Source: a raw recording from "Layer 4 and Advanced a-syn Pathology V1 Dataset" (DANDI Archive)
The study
Alpha-synuclein preformed fibrils, which seed Lewy-like aggregates, were injected into mouse primary visual cortex (V1). Neuronal calcium was imaged there in vivo, in layer 4 at 3-6 months after injection and in a different mouse line at 11-13 months.

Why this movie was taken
It is one of many runs collected to follow V1 activity; nobody chose it for its content. It is a spontaneous run in a live Scnn1a-Cre:GCaMP8s mouse, 6 months after injection; whether fibrils or control is not stated. Two-photon imaging shows GCaMP8s, mainly in layer 4 excitatory neurons, which brightens when they fire; it does not label aggregates. Left: fluorescence, fixed contrast. Right: the same field as dF/F, the rise above each pixel's 30th percentile in this clip, black 0% to white +90%; fine speckle is noise and embossed edges are tissue motion. The clip is 150 frames, 0 to 59.6 s, 0.4 s apart, each averaging 4 raw frames (raw 432-1031 of 3000, 10 Hz), so brief events are blurred. Frames were rigidly aligned (largest shift 1 px), downsized and smoothed. No spatial scale; orientation may be rotated or mirrored.

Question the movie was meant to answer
What spontaneous calcium activity, if any, do the labelled neurons in this field show over the minute, and where and when?

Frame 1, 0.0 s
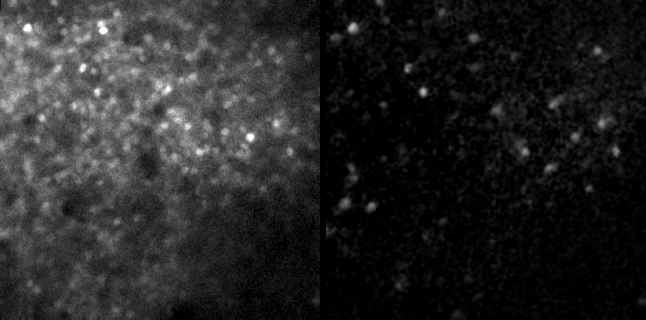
This is layer 4 of mouse primary visual cortex, where small, densely packed excitatory neurons receive visual input from the thalamus and from each other, and pass it mainly to layers 2/3. When one fires, calcium enters through voltage-gated channels and binds GCaMP8s. The sensor rises within tens of milliseconds, so what outlasts a 0.4 s frame here probably reflects bursts or repeated firing. Without a visual stimulus, activity should reflect recurrent and thalamic drive and the animal's arousal. The run probes that baseline six months after injection. In other work, alpha-synuclein aggregates disturb synapses and excitability, but this movie cannot show aggregates, and the treatment is unknown.

At the outset the network is sparsely active. Perhaps fifteen to twenty compact, soma-sized spots stand above their own baselines, scattered among many labelled cells that are near theirs, so there is no population-wide event. Resting brightness is a poor guide to firing: one very bright pair of cells shows almost no dF/F, which suggests high expression or steadily raised calcium. Unlabelled gaps are probably blood vessels, and the dim region probably has weaker labelling or poorer optical access, so its silence is uncertain. A single frame cannot tell whether the active cells are rising or decaying.

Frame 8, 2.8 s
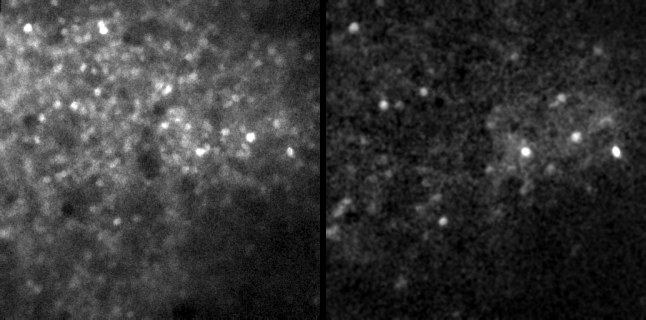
The active set turns over within three seconds, as different neurons fire at staggered times. One soma in the densely labelled patch beside the central vessel-like gap, already raised at the start, climbs from 0.8 s and stays bright from 1.2 to 2.8 s. At 2.0–2.4 s, five neurons that were only weakly raised step up within two frames: two farther toward the dim flank first, then one on the opposite side, one well below the patch and one in the upper tissue. Their sustained brightness probably means repeated spikes rather than single ones. Several other cells bright at the outset fade within about 1–2 s, so they were probably in the decay of earlier transients, while one near the top corner stays raised throughout.

A faint haze around the central patch, stronger there than in the rest of the field at 1.6–2.0 s and clearest now, suggests that local neuropil (dendrites, axons and out-of-focus cells) is becoming active too. It dips at 2.4 s, so it is tentative. Shared recurrent or thalamic input could explain both the haze and the near-coincident steps, but five cells in one second could also coincide by chance.

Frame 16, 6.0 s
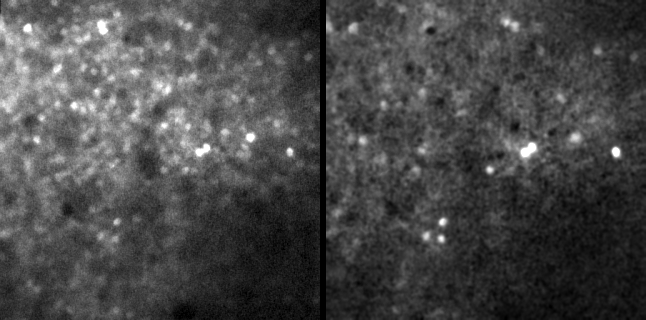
Between about 4.8 and 5.6 s the sparse activity gives way to a broader rise, as small groups of neighbouring neurons become active together. Well below the central patch, one cell dims while a second rises from about 4.0 s. By 5.6 s the first has recovered and a third has joined, making a tight trio. A pair near the top edge brightens over the same window, as does a soma at the patch's lower border. The persistently bright central neuron gains an active immediate neighbour at 5.6–6.0 s. Shared input or mutual excitation could cause this clustering, but a few pairs could also coincide by chance.

The central cell and the far-flank cell stay high throughout, probably through continued firing, while one active earlier on the opposite side fades after 3.2 s.

Diffuse signal also rises by about 25–30% of baseline across the whole field at 5.6–6.0 s. The dim region rises by nearly the same fraction, although the dF/F map damps it. Summed neuropil activity, perhaps from an arousal change, could explain this: in mouse V1, neuropil fluctuations are coherent over at least 200 µm (PMC5519560). The dark spots within it are mostly somata that are bright at rest and gain little, so they do not indicate movement.

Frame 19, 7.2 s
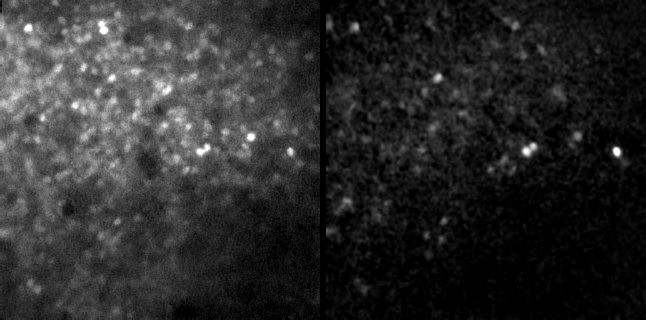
The broad rise ends here, and the network returns to sparse firing by a few neurons. Diffuse signal is still high at 6.4 s, eases at 6.8 s and falls by half again by 7.2 s. The trio, the top-edge pair and the soma at the patch's lower border fade with it, probably as firing stops and calcium is cleared.

Some cells do not follow this decline. A soma in the upper labelled tissue appears at 6.4 s, peaks at 6.8–7.2 s and stays bright as the haze falls, so its rise is its own activity. A weaker spot near the side edge, level with the tissue above the trio, also emerges at 6.8 s. The central cell and the far-flank cell remain strongly active, and the far-flank cell even gains relative to its surroundings; the central cell's neighbour is only slightly below its peak.

The dim region darkens together with the rest of the field. No sideways displacement of the tissue accompanies the fall, and the somata stay equally sharp, so falling neuropil activity is likelier than movement. The diffuse light still cannot be assigned to particular processes or out-of-focus cells, and a small change in depth is not excluded.

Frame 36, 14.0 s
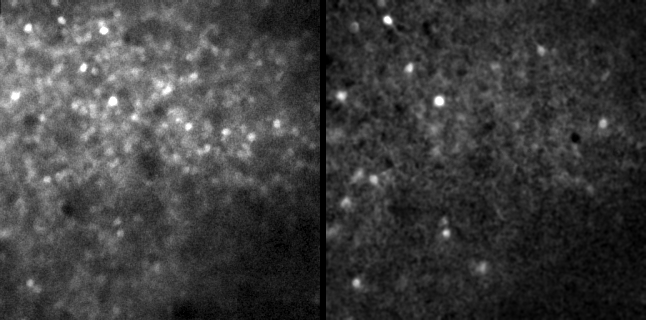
The network quietens and then recruits a largely different set of neurons. By 8.4 s few cells stand out. The central and far-flank cells are fading, still about a quarter above baseline at 10 s and near it by about 11–12 s, ending long active episodes.

New activity builds cell by cell. A soma in the upper tissue brightens from about 9 s, and one at the side edge over the same time, strengthening from 10.4 s. Another, just below the cell that peaked near 6.8 s, is faint at 10.4 s, strong by 11.2 s and still very bright at 14.0 s, which suggests sustained repeated firing. At 12.4 s a bottom-corner neuron jumps from near baseline to strong signal in one 0.4 s step, as a neighbouring pair toward the side edge strengthens beside a cell below it that has been active since about 7 s. By 14.0 s a top-edge cell is much brighter, and a cell near the trio's site has switched on.

Haze rises twice, at 12.0–12.8 s and again at 14.0 s, with near-baseline signal between. The first rise is strongest around the active upper and side cells, as local neuropil activity would be; the second covers all regions. One normally bright neuron beside the central patch looks dark at 14.0 s only because it stays at its baseline while the haze rises around it.

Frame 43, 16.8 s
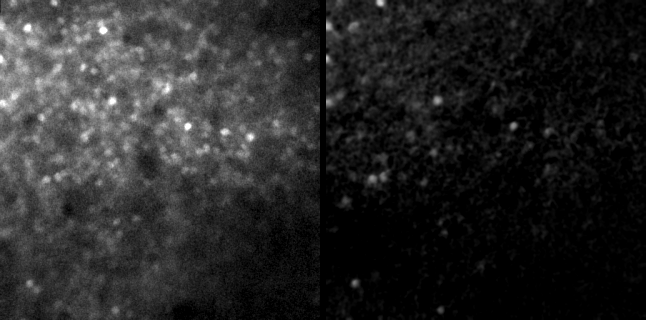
Two immediately adjacent neurons toward the side edge become strongly active together. At 14.4 s one jumps from baseline and the other, already moderately active as part of the earlier pair, strengthens in the same 0.4 s step; the new partner lies on its other side. Both climb to a shared peak at about 15.2–15.6 s and then fall by half or more by 16.4 s. Shared input or mutual excitation could synchronise them, but one event cannot separate these from chance.

The same step recruits a neuron close to the top edge, which persists as another top-edge neuron fades. Diffuse signal is also high then, so these onsets come with a broader rise. Firing elsewhere stays staggered. A central-patch cell and a bottom-edge cell appear by 15.2 s, the former peaking near 16.0 s. The strong upper-tissue cell holds its level until 16.0 s and only then drops, so its long burst is probably ending.

Between 16.4 and 16.8 s diffuse signal drops abruptly, even in the dim region, and the tissue shifts sideways slightly in the same step. Movement may therefore contribute, so falling cell signals there are ambiguous.

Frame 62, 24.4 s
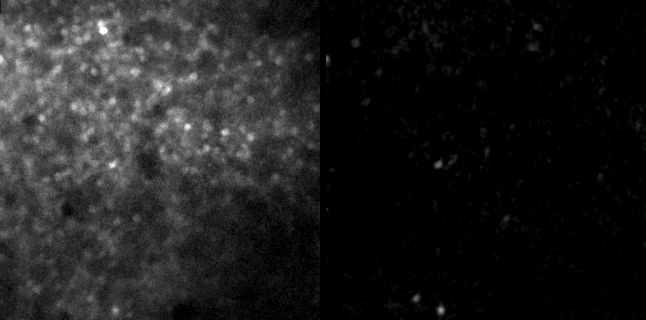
The network settles back into sparse firing, with little of the shared haze. By 18.0 s the diffuse signal is low, and by 19.2 s the synchronous side-edge pair and the upper-tissue cell have nearly faded, as expected when firing stops and calcium is cleared. At 19.2–20.8 s only two to seven detected neurons are clearly active. A few sustain activity on their own: the bottom-edge neuron is strong from 17.6 to 23.2 s, then weakens, probably after several seconds of repeated firing. A patch beside the central gap stays raised from about 17.6 to 23.6 s. It is irregular, so it may combine a soma with nearby processes.

Recruitment picks up slightly at 21.2–21.6 s, when two adjacent neurons near the top, toward the dim flank, appear together and decay over about 2 s. The central-patch neuron re-brightens too. The sharpest event is at 23.6 s: a compact soma next to the irregular patch jumps from baseline to strong signal within one 0.4 s step and has lost about half by 24.4 s, as after a brief burst. A faint haze at 23.2–23.6 s, strongest in the lower tissue on the side away from the dim region, accompanies it and a second bottom-edge cell, so modest local input could have driven them.

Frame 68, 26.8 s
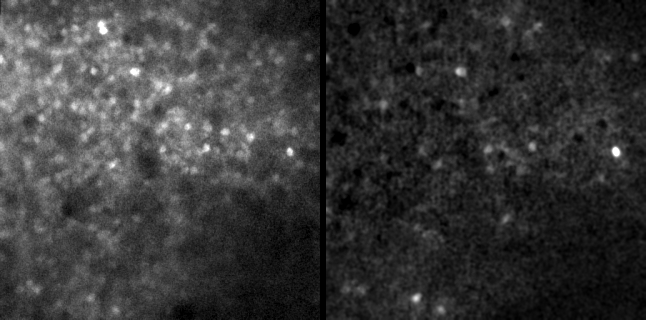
A neuron at the far flank fires the strongest event of this interval. It is near baseline at 24.8 s, appears at 25.2 s and climbs to near the top of the dF/F scale by 26.0 s, where it stays through 26.8 s. A rise over several frames followed by a plateau suggests accumulating calcium from a burst or continued spiking, not one spike.

Other neurons join more modestly. A soma in the upper tissue is visible from 25.6 s and strengthens to 26.8 s, while several cells along the central patch's lower side brighten by 26.0 s. One member of the very bright pair also rises by about a third at 25.6 s, so high resting brightness does not prevent a response. The soma beside the central gap fades after 25.2 s, and the two bottom-edge neurons swap dominance, so their firing is not locked together.

Diffuse signal rises at 25.2 s, as the far-flank cell starts, dips at 26.4 s and returns at 26.8 s. Shared neuropil input could contribute. The dark spots within it are mostly somata bright at rest that stay at baseline, and no sideways shift accompanies the rise, so movement is not indicated. The far-flank cell far exceeds this background, so its activity is secure; the weaker patch responses are less certain.

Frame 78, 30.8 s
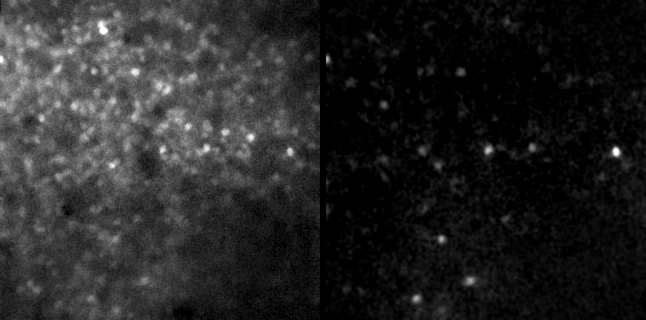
The network stays sparse, and several neurons hold their activity for seconds while others join singly or in small groups. The far-flank cell remains near the top of the dF/F scale throughout, now over five seconds, so it is probably still spiking rather than decaying from one burst. The upper-tissue soma peaks near 27.6 s and declines slowly. At 27.2 s two distant neurons step up in the same frame: one lower and toward the opposite side, which stays strong through 29.6 s and then dims, and one in the lower tissue, which persists.

Recruitment continues as another neuron, nearer the bottom edge, appears by 29.6 s and strengthens by 30.8 s. One earlier bottom-edge cell fades early while the other weakens only gradually. A side-edge soma, weakly raised before, is strong from 28.8 s.

Diffuse signal drops at 28.0 s, recovers, then falls again by 30.8 s. The brightest cell at the patch's lower border outlasts both drops, so its activity, uncertain before, now looks genuine. These mixed time courses favour separate firing episodes, with shared input at some onsets, over one drive for all.

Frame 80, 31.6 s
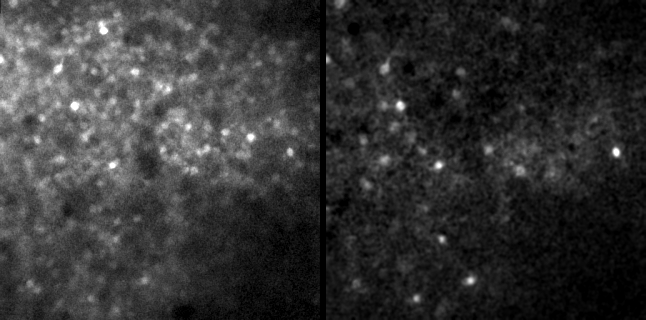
The network shifts from staggered firing to a cluster of near-coincident onsets. At 31.6 s several neurons in the upper and side tissue brighten within one 0.4 s step. The strongest sits beside a weakly active neighbour and was only faint at 31.2 s. Another, nearer the central gap, was weakly active from 30.8 s and now jumps, probably with a burst. Half a dozen dimmer somata join them. The grouping exceeds what independently timed neurons of this field would usually give, so shared thalamic or recurrent input, perhaps with arousal, probably recruits them together.

One soma higher up appears with a thin process attached, probably a dendrite carrying calcium too, though a change of depth could have brought it into the plane. Haze rises at 31.2 s, before most of these onsets, and is twice as strong around the central patch as in the upper tissue, as neuropil input would be. The dark spots at 31.6 s are mostly somata bright at rest that stay at or below baseline, so they do not point to movement.

The far-flank and lower-tissue neurons stay active, and the patch's lower-border cell that was bright earlier keeps fading, so the recruitment is selective.

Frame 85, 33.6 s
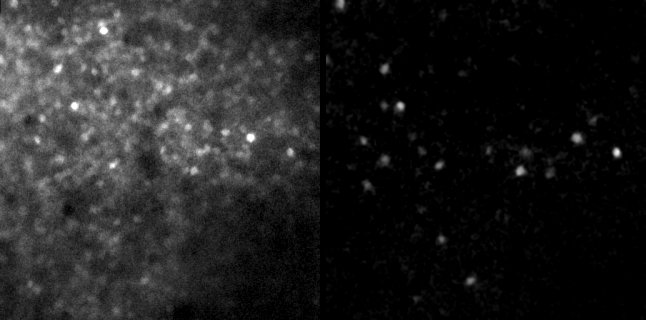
The recruitment cluster winds down unevenly, leaving a sparse set of neurons with sustained activity. The strongest upper-tissue cell and the one nearer the central gap peak around 31.6–32.4 s and then decline slowly, as expected if their bursts taper while calcium is cleared. Two dim upper responses mostly fade, but three dim somata toward the side edge stay compact as the haze falls, and remain at 33.6 s when it has almost vanished. Their activity therefore now looks genuine.

A neuron between the central patch and the far-flank cell, already bright at rest, joins late: it rises from 32.0 s and is strong by 32.8–33.2 s, so high resting brightness does not prevent a clear response. A second neuron at the patch's lower border, separate from the one now fading there, switches on at 31.6–32.0 s and stays active. The far-flank cell stays high, now for over eight seconds.

The thin process is clearest at 31.6 s, weakens, and returns at 32.8 s, just as its soma dips and re-brightens. It fades sooner than the soma afterwards. This match favours dendritic calcium over a change of depth, although the process is barely resolved.

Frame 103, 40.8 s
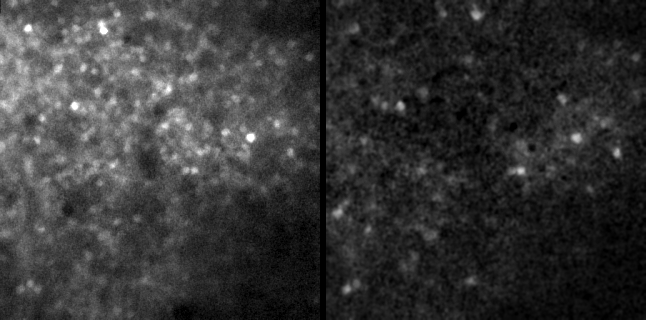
Activity contracts to a few persistent neurons by 36.0 s, then a burst centred on the central patch draws in the far flank. At 37.2 s the neuron that switched on at the patch's lower border about five seconds earlier climbs to near the top of the dF/F scale. Its immediate neighbour brightens more weakly, and diffuse signal surrounds a soma just above them. This halo is about three times the wider haze, so local neuropil and nearby cells probably share recurrent or common input. In the same 0.4 s step the far-flank cell, which had sunk to about a third of its peak, jumps back to strong signal, so the drive is not confined to the patch. The halo weakens by 38.0–38.4 s, while the border cell stays bright to 38.8 s and then fades, so the cell's firing probably outlasts the local drive.

The neuron bright at rest stays active throughout, while the far-flank cell falls again by 39.6 s. Recruitment then moves elsewhere: a flank cell peaks near 39.2 s, a bottom-corner neuron and a lower side-edge cell strengthen by 40.8 s, and a top-edge neuron switches on at 40.4–40.8 s as broad haze returns.

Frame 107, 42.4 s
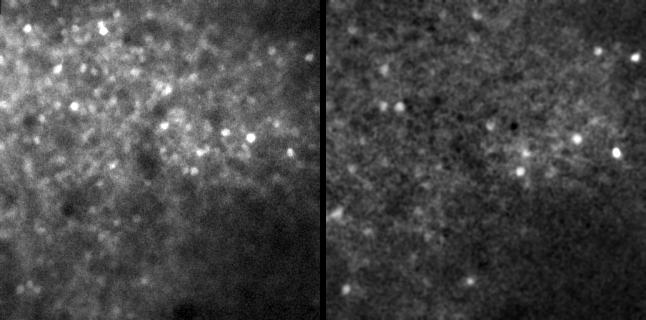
The network recruits a second, more distributed burst, with firing in single neurons leading a wider rise in background activity. The far-flank cell, which had declined again, reactivates sharply at 41.2 s and stays near the top of the dF/F scale, so its active state pauses and resumes repeatedly. Two neurons in the upper flank corner follow, modest at 41.2 s and strong by 41.6–42.0 s. In the central patch, the lower-border cell climbs to a peak near 42.0 s as its side neighbour fades, while a soma just above it and another near the central gap light up.

Diffuse signal strengthens first around the patch: at 41.6 s it is about 22% above baseline there, against 8% in the tissue farthest from it. By 42.4 s every region has reached about 25–30%. That order suggests local recurrent activity joined by broader input, perhaps arousal-related; movement alone would not be expected to start in one patch. One soma-sized spot in the patch looks dark because a neuron bright at rest stays at its baseline while the haze rises around it; it is simply not recruited. The top-edge neuron fades, so recruitment remains selective.

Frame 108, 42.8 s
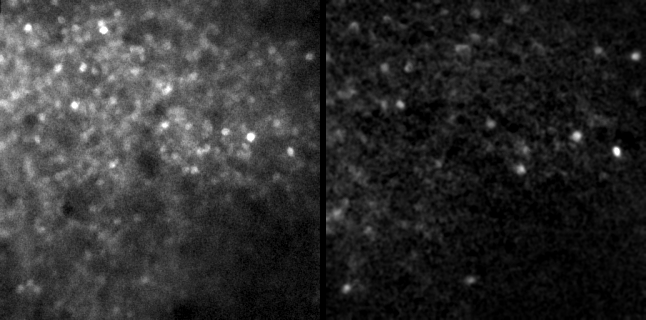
The network's broad rise collapses within one 0.4 s step, leaving a few neurons clearly active. Diffuse signal falls from about 24–32% to about 10% above baseline in every region, including the dim one, and the whole tissue shifts sideways by a small amount, well under 1% of the field. The shift shows that the tissue moved, but it does not by itself explain the loss: a shift of similar size at 4.0 s left the haze unchanged, and a similar loss at 20.0 s came with almost no displacement. Synchronised neuropil input ending therefore remains a good explanation, with arousal and a small body movement possibly occurring together.

The far-flank neuron stays near the top of the dF/F scale despite the shift, so its calcium remains high, probably through continued spiking. The neuron bright at rest changes little. The upper-flank corner pair and the patch's lower-border cell fall further while remaining visible; tapering bursts and lost background could both contribute. One upper-tissue neuron brightens against this trend, in fluorescence as well as dF/F, but its irregular outline means the shift could have produced some of that signal.

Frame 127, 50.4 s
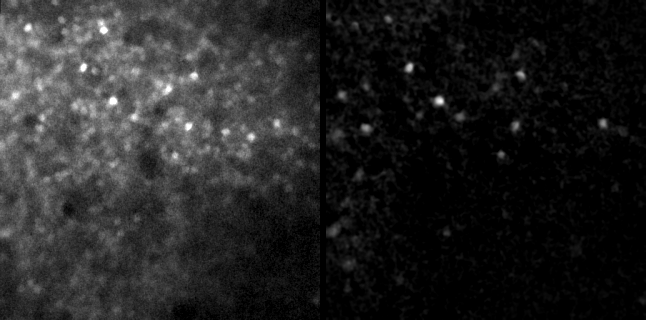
The network falls nearly silent and then recruits a different set of neurons, largely the same ones that were active at about 10–16 s. The far-flank cell and the neuron bright at rest fade through 44.0 s and are close to baseline by 46.4 s, probably because spiking stopped and calcium was cleared. One upper-tissue soma switches on at 44.4–44.8 s, during a brief faint haze, and holds at 45.2 s when the haze is gone, so its firing outlasts any shared trigger.

A second upper-tissue soma jumps at 45.6 s, reaches the top of the dF/F scale by 46.0 s, and the first nearly matches it by 47.6 s. Both stay strong for seconds, which suggests continued spiking. A side-edge cell and a central-patch cell join by 46.4 s, and a flank neuron by 46.8 s. Haze peaks at 48.0–48.4 s with embossed edges, so movement contributes, but these cells outlast it at 49.2 s. Both upper somata and the side-edge cell dominated the earlier episode and were almost silent between about 20 and 44 s. Such a return suggests an ensemble sharing input or connections. In layer 2/3 of mouse V1, spontaneous ensembles can recur for weeks (PMC8376248). By 50.4 s, another central-patch neuron and one in the upper flank have joined, while the second upper-tissue soma weakens.

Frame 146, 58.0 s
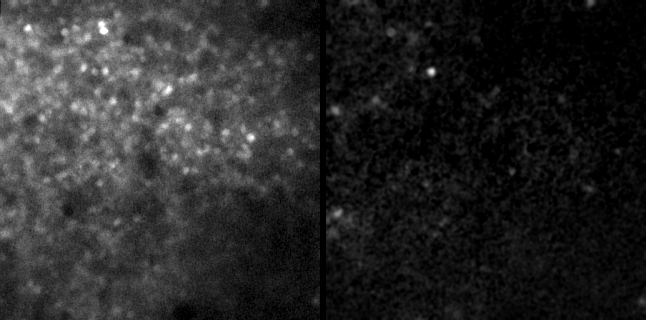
The network winds down from its latest group of active neurons to near silence, with only isolated cells joining. The two strong upper-tissue somata fade over about 4–5 s and are faint by 55.6 s. GCaMP8s usually decays in well under a second after a single spike, so their firing probably tapers rather than stopping at once. Meanwhile a neuron at the central patch's lower border jumps from baseline to near the top of the scale between 50.4 and 51.2 s, then declines slowly through 55.6 s. It is the side neighbour that was only weakly active when the other border cell burst at 37.2 s; that cell now stays quiet, so the two can fire independently.

A different upper-tissue soma, close to one of the fading pair, switches on at 56.0 s, is strong at 56.4 s and remains bright at 58.0 s. Its onset coincides with a brief field-wide haze at 56.0 s, so shared input could have triggered it, but it outlasts that haze by at least two seconds through its own firing.

One member of the very bright pair rises modestly from about 55.6 s, so its high resting signal does not mean saturation. Broad haze begins to return at 58.0 s with weak side-edge spots; neuropil activity and movement remain inseparable there.

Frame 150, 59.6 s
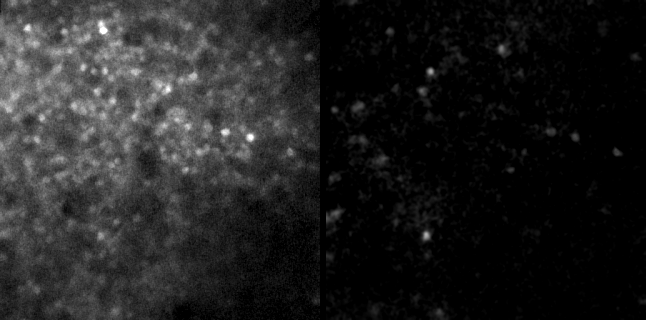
The minute ends with a brief field-wide rise that briefly reactivates several earlier neurons, then subsides to a sparse, changing set. Diffuse signal is highest at 58.4–58.8 s and collapses by 59.2 s, even in the dim region, with almost no sideways displacement. Synchronised neuropil input could explain it; a change in depth or in overall brightness is not excluded.

The far-flank cell, silent since about 46 s, returns at 58.4 s together with the neuron bright at rest and the central-patch cell that was strong in the first seconds. All three dim by 59.6 s, as if one shared input had recruited them. A lower-tissue neuron, one of the early trio, joins at 58.4 s, strengthens by 58.8 s and stays bright after the haze falls, so its firing looks genuine. A fainter halo lingers around it, perhaps from local neuropil. The upper-tissue soma remains active but dims, while a close neighbour becomes clear at 59.2 s. Another upper neuron and a cell between the central patch and the flank appear only at 59.6 s, so some recruitment continues without a field-wide rise.

Over the minute, layer 4 shows staggered, often seconds-long episodes with occasional clustering and one returning group. Without known treatment or a comparison, none of this can be attributed to alpha-synuclein.

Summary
Layer 4 excitatory neurons combine thalamic and recurrent input; when they fire, calcium entry brightens GCaMP8s. Without a stimulus, this network fired sparsely, with active neurons changing over seconds. Small groups rose with diffuse signal at 4.8–6.4 s, then activity thinned from 8.4 s. A different set built up from about 9 s to 14.0 s, and two adjacent side-edge neurons became strongly active together at 14.4 s. The network was quietest near 20 s. The far-flank cell was active for the first ten seconds, again from 25.2 s for roughly eleven seconds, and again at 37.2, 41.2 and 58.4 s. Several upper and side neurons joined near-coincidentally at 31.6 s. The central patch had a burst at 37.2 s, in step with the far flank, and a wider one at 41.2–42.4 s. After near silence at 45.2 s, much of the 10–16 s set returned, led by two upper-tissue neurons that faded by 55.6 s. Sparse recruitment continued to 59.6 s. Field-wide haze came and went, mostly without matching sideways movement.

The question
The movie answers it partly. Many labelled neurons were clearly active, mostly in staggered episodes with a median of about 3 s, the longest about 20 s, with occasional clustering. Onsets tended to come as the diffuse signal rose, more often than chance timing would give. The 0.0, 14.0 and 30.8 s frames show different sparse sets; 42.4 s shows strong cells within broad haze, and 59.6 s shows a few cells after haze has collapsed. Activity was commonest in the densely labelled tissue and central patch. Silence in the dim region is uncertain because labelling or optical access may be poor. Spike counts, brief events and neuropil contributions remain unresolved, given 0.4 s averaging, possible changes of depth and contamination from neighbours. Nothing here identifies a fibril effect.

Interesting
1. A group of neurons may form a recurring ensemble. The pattern of active cells at 46–51 s closely resembles that at 11–16 s, beyond what randomly shifting each neuron in time gives, although its main members were almost silent at 20–44 s. Slow drift in imaging depth could add to the match. Confidence: high for recurrence within this clip, low to moderate for connectivity. Test: look for it across the full run and in later sessions, then stimulate members singly.

2. The central patch may hold a coupled group within a wider network. At 37.2 s a halo and nearby cells brighten about three times more than the field-wide haze, while the far-flank cell restarts in the same step. Shared thalamic input or out-of-focus neurons could explain it equally well. Confidence: low to moderate for coupling. Test: neuropil-corrected correlations over the full run against time-shifted controls, then holographic stimulation of single cells.

3. The far-flank neuron repeatedly enters long active episodes, several restarting with a rise in diffuse signal, suggesting slow state or input changes, or altered excitability. In another fibril model, layer 2/3 neurons of somatosensory cortex showed more spontaneous activity and synchrony (PMC8643497), but this mouse's treatment is unknown. Confidence: high for repeated activity, low for cause. Test: track pupil and running, and compare many cells across known fibril and control mice.

